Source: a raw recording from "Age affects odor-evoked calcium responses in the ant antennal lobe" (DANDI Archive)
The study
The authors image odour responses in the antennal lobe of living clonal raider ants (Ooceraea biroi) and ask whether odour coding differs between young, nurse-like workers (about two weeks old) and older, forager-like workers (about two months old). They give five general odorants, two alarm pheromones or paraffin oil solvent.

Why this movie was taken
It is one trial of many in that collection, not chosen for what it shows; the same ant has other trials, including another with this odour. A 61-day-old worker gets 48% ethylpyrazine, a general odorant, triggered from 2.4 to 7.4 s. GCaMP6s reports calcium in Orco-positive olfactory sensory axons in the glomeruli. Two-photon, right antennal lobe; up is lateral, right is anterior, though the picture may be rotated or mirrored. Top row: mean of 4 planes 25-70 µm deep; bottom row: 4 planes 85-130 µm deep; other depths are missed. Left: fluorescence. Right: dF/F against the first 3 volumes (dark grey none, brighter a rise, black a fall). 40 volumes, 1.21 s apart, 0-47.18 s; 0.385 µm per pixel. Aligned in x and y only; depth shifts and bleaching are uncorrected and can change brightness.

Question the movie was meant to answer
Does calcium in this older ant's glomeruli change around the odour, and if so where, when and for how long?

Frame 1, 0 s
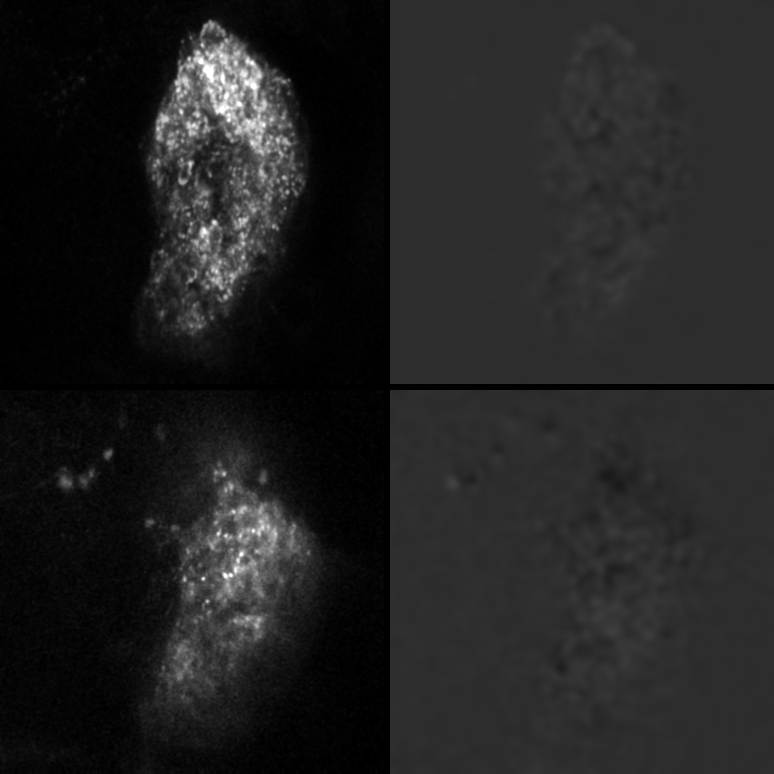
The axon terminals of Orco-positive olfactory sensory neurons fill this ant's right antennal lobe, and before the odour they sit near their resting calcium level. Their cell bodies lie in the antenna. There, an odorant binding a receptor-Orco channel depolarises the neuron, and spikes travelling to the lobe open voltage-gated calcium channels in the terminals, driving transmitter release onto projection and local neurons. In insects generally, axons sharing a receptor converge on the same glomerulus, and clonal raider ants have roughly 500 glomeruli, so an odour's identity can be read from which ones light up. GCaMP6s reports that presynaptic calcium, smoothed by its slow decay.

The ethylpyrazine pulse, triggered at 2.4 s, will test which terminals in this forager-aged worker respond, and for how long. For now, resting GCaMP fluorescence outlines a densely packed, speckled neuropil, probably clustered axon branches and boutons, around a dimmer core in the shallower planes. Brightness here mixes indicator amount, axon density and basal calcium, so brighter regions are not necessarily more active. The dF/F shows only faint mottling with no glomerulus-sized rise; this volume is part of its own baseline, so a value near zero is partly built in.

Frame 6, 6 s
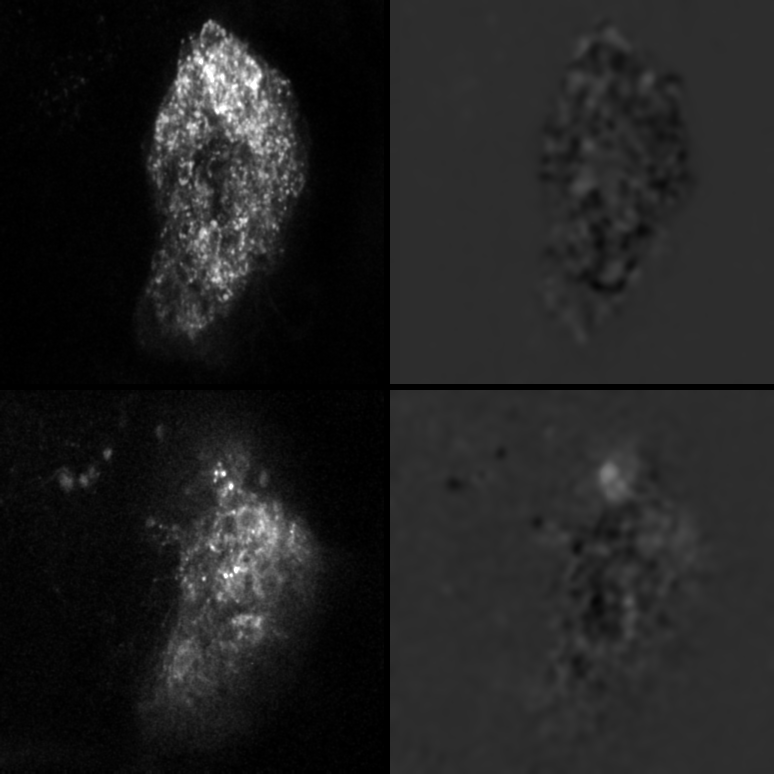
A small group of Orco-positive terminals at the probable lateral end of the deeper lobe may be answering ethylpyrazine with sustained calcium entry. Their GCaMP signal rises as a compact, roughly glomerulus-sized spot that is present by about 2.4 s and strongest at 6 s, with the odour valve still open. If this is a response, continued receptor-Orco current is probably keeping the axons spiking, and the indicator sums that calcium. A fainter rise along the anterior edge peaks near 4 s and then weakens. Just inside that edge a rounded patch gains about 7% at 6 s; odour could be starting to drive its axons, but similar small changes occur elsewhere in the lobe.

The cause is not settled. The lateral spot appears almost at the trigger, early for odour to arrive, and that volume belongs to the baseline, which explains its darkness at 0 and 1 s. Bright puncta sharpen there while isolated ones nearby dim, so a depth shift could contribute. The shallow terminals show only patchy falls, more consistent with shift or bleaching than with inhibition; no clear glomerular response appears there.

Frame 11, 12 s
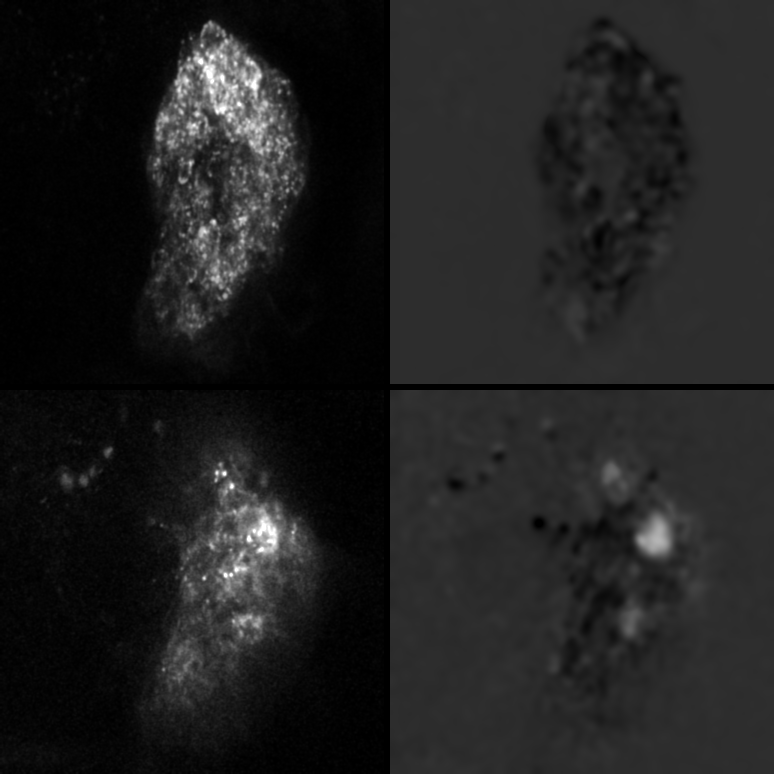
Orco-positive axons in one deep glomerulus, toward the lobe's anterior-lateral side, are now loading strongly with calcium, making this the clearest candidate ethylpyrazine response so far. Their GCaMP signal stands clear of baseline at 7 s after a faint start at 6 s, climbs steeply through 10 s and is still rising, more slowly, at about 60% above baseline by 12 s. The spot is about 12 µm across and bright enough to see in the raw fluorescence while surrounding neuropil dims. Such a local rise fits one receptor class firing better than a lobe-wide depth shift does.

The rise begins roughly 4 s after the trigger and continues past valve closure at 7.4 s. In this ant's isopropanol trial the deep signal also starts at 6-7 s, so odour travel probably explains the delay. Here lingering vapour could explain the continued climb, with GCaMP6s's slow decay prolonging the signal; sustained firing is also possible. A weaker, elongated patch more medially strengthens alongside it, perhaps a second, less sensitive input.

The earlier lateral spot fades slightly instead of following this time course, weakening its case as an odour response. Isolated puncta keep darkening, consistent with shift or bleaching, and shallow terminals still show no clear glomerular rise.

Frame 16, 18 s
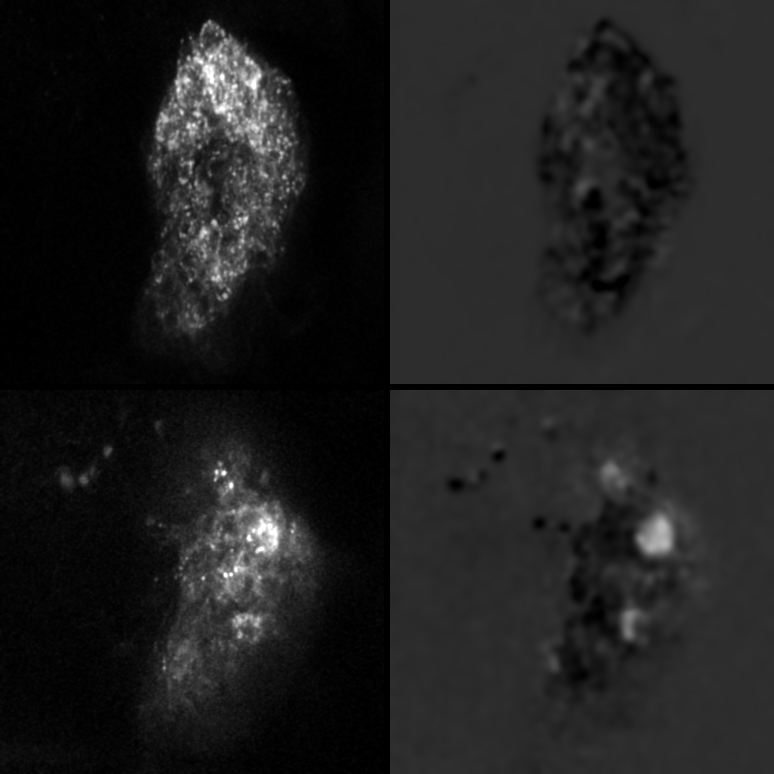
The Orco-positive axons in the deep anterior-lateral glomerulus hold their calcium high instead of recovering. Their GCaMP signal levels off at about 13 s and stays 66-69% above baseline to 18 s, over 10 s after valve closure. GCaMP6s usually decays within a few seconds, so slow indicator decay cannot by itself explain this. Continued firing is more likely if concentrated ethylpyrazine lingers around the antenna or is slow to leave the receptors; in flies, some receptor-odorant pairs keep neurons firing for minutes after a half-second puff (PMC4735300). Slow calcium clearance from the terminals could add to it.

The weaker medial patch becomes a partial ring, as the raw signal there resolves into a clearer rosette. In honeybees, sensory axons branch mainly in a glomerulus's outer region (PMC4148592), so this may be such a shell. Its sharpening could reflect focus as much as calcium.

Other deep and shallow neuropil dims further, again fitting depth shift or bleaching. Drift may therefore also help maintain the main plateau. The lateral spot persists without a distinct odour time course.

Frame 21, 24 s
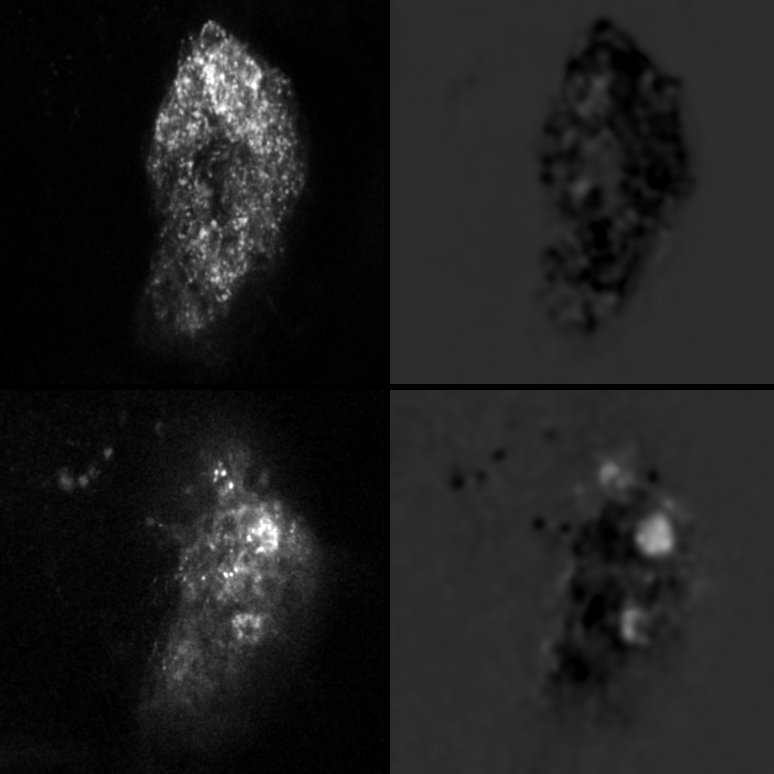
The Orco-positive axons in the deep anterior-lateral glomerulus still have not recovered: their GCaMP signal is about 60% above baseline at 24 s, almost 17 s after valve closure, against nearly 70% at its height. Neighbouring neuropil dims by a similar fraction, so calcium itself may not have fallen. If ethylpyrazine vapour still reaches the antenna, the response shows little of the decline that receptor adaptation or presynaptic inhibition by local neurons could cause. Otherwise, the receptors or terminals must be slow to shut off. In fly sensory terminals, calcium outlasts the electrical response to strong odour (PMC4994068), so calcium alone cannot show that spiking continues.

The shallow terminals dim further while keeping much the same pattern of falls, as bleaching would produce. One isolated deep punctum becomes less dark, which bleaching should not do, so a small depth shift probably contributes. The main glomerulus barely changes through this, making focus a weaker explanation for its plateau.

The medial patch persists as a C shape, still possibly a glomerular shell. The lateral spot weakens around 21-22 s and returns, behaving more like fluctuation than an odour response. No additional glomerulus joins.

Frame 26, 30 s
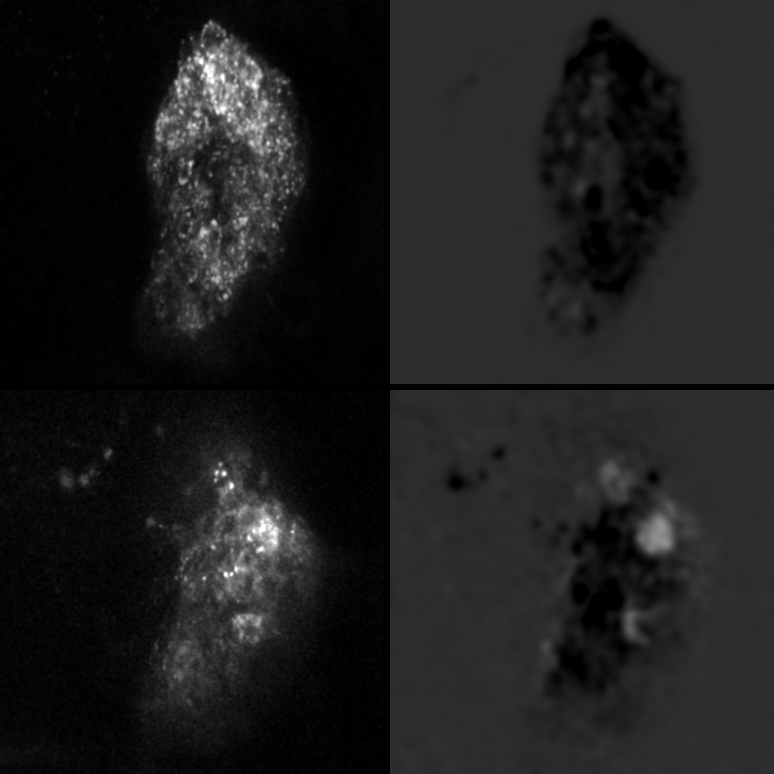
The Orco-positive axons in the deep anterior-lateral glomerulus show no calcium fall that stands apart from their surroundings. Their GCaMP signal slips from about 60% to 50% above baseline between 24 and 30 s, but non-responding deep neuropil darkens by nearly the same fraction, so bleaching or depth drift could account for the slip. These terminals are therefore probably still loaded with calcium about 23 s after valve closure, as slow receptor shut-off or lingering ethylpyrazine would allow.

The medial patch weakens more clearly, shrinking from a C to a thin hooked strip. About half of that loss comes in one step between 27 and 28 s, and the lateral spot drops in the same volume. Calcium leaving two separate inputs would hardly fall together so abruptly, so a small tissue movement is the likelier cause, although weakening odour drive to a less sensitive receptor class remains possible.

Shallow terminals keep dimming and still show no glomerular rise.

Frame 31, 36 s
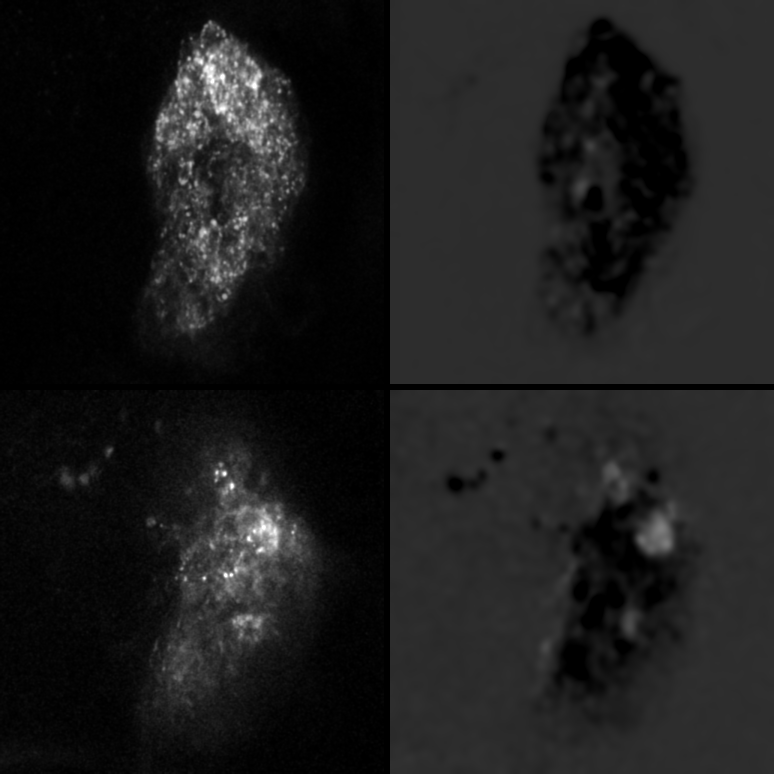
The Orco-positive axons in the deep anterior-lateral glomerulus now begin to dim faster than the tissue around them, so slow calcium unloading becomes more plausible. Their GCaMP signal drops from about 50% to 35% above baseline between 30 and 36 s, while neighbouring neuropil loses only a few percent, yet it stays clearly raised almost 29 s after valve closure. A decline this late and gradual fits lingering ethylpyrazine or slow receptor shut-off better than a brief burst of spikes followed by normal calcium clearance. A small change of focus could still take part.

The medial patch shrinks to a faint remnant, but the raw rosette beneath it keeps its outline and contrast. This glomerulus is therefore still largely in view, and the remaining weak signal falls roughly with its neighbours, so it gives no separate evidence of odour recovery.

Shallow terminals darken more along the anterior side than the posterior, an uneven pattern that suggests a depth shift or tilt as well as bleaching. The lateral spot only fluctuates, and no new glomerulus is recruited.

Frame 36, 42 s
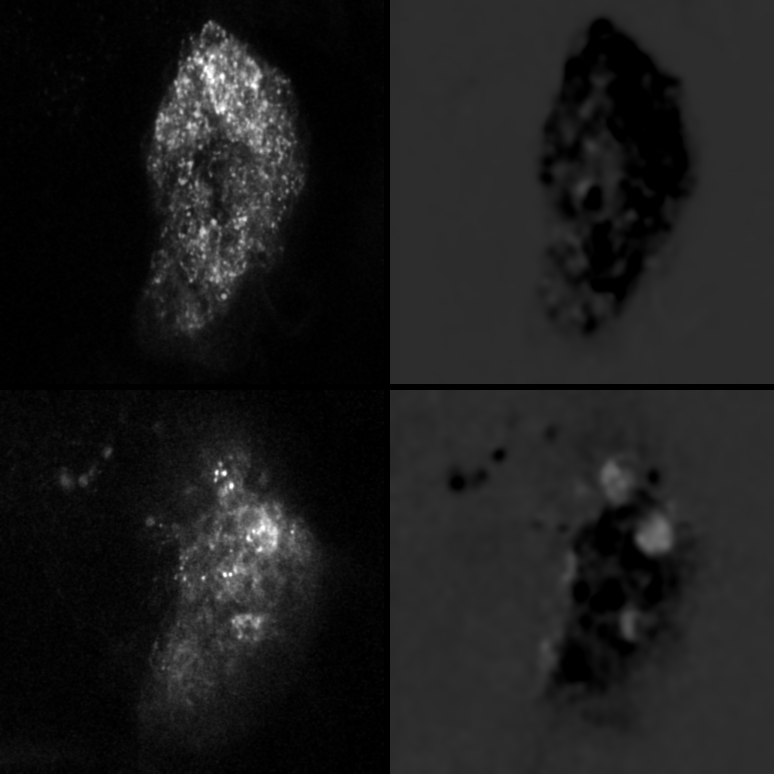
The Orco-positive axons in the deep anterior-lateral glomerulus still hold calcium above baseline at 42 s, nearly 35 s after valve closure, and their slow decline makes no clear further progress after 36 s. Clearance has not caught up with calcium entry, probably because residual ethylpyrazine or slow receptor shut-off keeps these axons firing, although drift could bias the level.

The weaker signals flicker. The medial patch regains a C outline from 38 s but gains only a few percent, over a raw rosette that hardly changes. The lateral spot strengthens around 39 s and, after a dip at 40 s, stays brighter, and a thin strip along the posterior edge appears by 41-42 s. No second odour pulse is listed, and small changes scattered along edges fit tissue moving in depth better than renewed firing, though spontaneous activity remains possible. Shallow terminals barely change.

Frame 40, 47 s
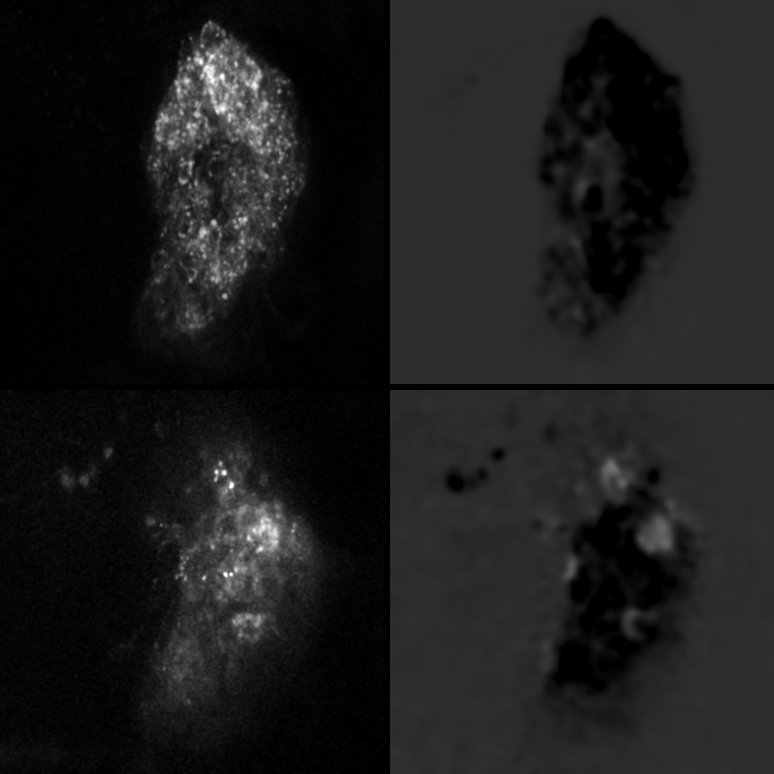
The Orco-positive axons in the deep anterior-lateral glomerulus end the trial with calcium still above baseline, almost 40 s after valve closure. Their signal dims from about 34% to 25% above baseline between 42 and 47 s and its outline becomes more ragged, so slow calcium clearance and a small change of focus may both contribute. Full recovery lies beyond this recording.

The medial patch fades further even as its strip reopens into a C, the lateral spot breaks into finer bright and dim parts, and a narrow posterior-edge patch brightens to about 30%, all without a new odour pulse. These mixed, local changes suggest tissue shifting in depth rather than new receptor input. Shallow terminals remain below baseline with no glomerular rise.

Ethylpyrazine therefore has one convincing candidate target among the sampled planes: its calcium rose from 6-7 s, levelled off by about 13 s and, allowing for dimming around it, fell only modestly after 30 s. This ant's repeat trial shows a similar lasting rise in the same part of the lobe, which makes drift an unlikely cause of the rise. Spike recordings and vapour measurements would be needed to separate lingering odour from slow receptor shut-off.

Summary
Odorant binding to receptor-Orco channels in the antenna drives spikes to the antennal lobe, where calcium entry at the axon terminals releases transmitter onto projection and local neurons. In insects generally, axons sharing a receptor converge on one glomerulus, so the pattern of active glomeruli can represent an odour.

In this forager-aged worker, Orco-positive axons in one deep anterior-lateral glomerulus, about 12 µm across, began loading with calcium at 6-7 s, roughly 4 s after the trigger. They climbed steeply through 10 s, levelled off near 70% above baseline from about 13 s and were still near 60% at 24 s, long after valve closure at 7.4 s. The signal then sank to about 25% at 47 s. Neighbouring neuropil also dimmed, so a fall in calcium itself is separable only after 30 s, and is modest. Lingering ethylpyrazine or slow receptor shut-off probably prolonged the response, since GCaMP6s decay alone is too fast.

A medial C-shaped patch rose alongside it, more weakly, then lost strength partly in one abrupt step at 27-28 s. A lateral spot brightened from the trigger and only fluctuated. Shallow terminals and much of the deep neuropil dimmed progressively, in patterns fitting bleaching plus a depth shift better than inhibition.

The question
The movie answers partly. Calcium most convincingly rises in one deep anterior-lateral glomerulus: it is absent at 0 s, strong in both raw fluorescence and dF/F at 12 s, still near plateau at 24 s, and reduced but present at 36 and 47 s. Onset is at 6-7 s; recovery lies beyond the recording, so duration is only a minimum of about 40 s, with late levels biased by dimming. The same ant's repeat trial shows a stronger, equally lasting rise in the matching region, and another older ant given this odour has a lasting rise in a similar place. A solvent trial from a different, younger ant shows only weak, patchy rises that fade by about 25 s. Ethylpyrazine is therefore the likely cause, though solvent in this ant was not compared. The medial patch is a possible second response, but the repeat trial does not reproduce it clearly. The lateral spot starts too near the trigger and shows no lasting rise in the repeat. Shallow planes show no glomerular rise, and unsampled depths remain unknown.

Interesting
First, the main glomerulus keeps its calcium high with little early decline. In this ant's isopropanol trial the deep signal begins at a similar time but largely falls back by about 20 s, so the persistence is not simply a property of the odour delivery. Ethylpyrazine vapour may linger more, or its receptor may shut off slowly, as some fly receptors do with particular odorants (PMC4735300). I am fairly sure of the persistence, unsure of the cause. Measuring vapour with a photoionisation detector while recording spikes from the antenna, across several concentrations, would separate these.

Second, only one glomerulus responds convincingly to a concentrated odour, and the repeat again gives one dominant spot, suggesting sparse recruitment. My confidence is moderate for the dominant glomerulus and low for its being alone, because depths are missed and averaging planes could hide weak responses. Full-volume imaging over a dilution series would test it.

Third, the medial patch brightens as a C around a dimmer centre, resembling the outer region where sensory axons branch in honeybee glomeruli (PMC4148592). It rises with nearly the same time course as the main glomerulus, so it could show calcium confined to a shell. Confidence is low because the repeat does not reproduce it clearly and part of its loss coincides with an apparent movement. A calcium-insensitive red label in the same axons, with finer depth sampling and axial correction, would distinguish activity from focus.

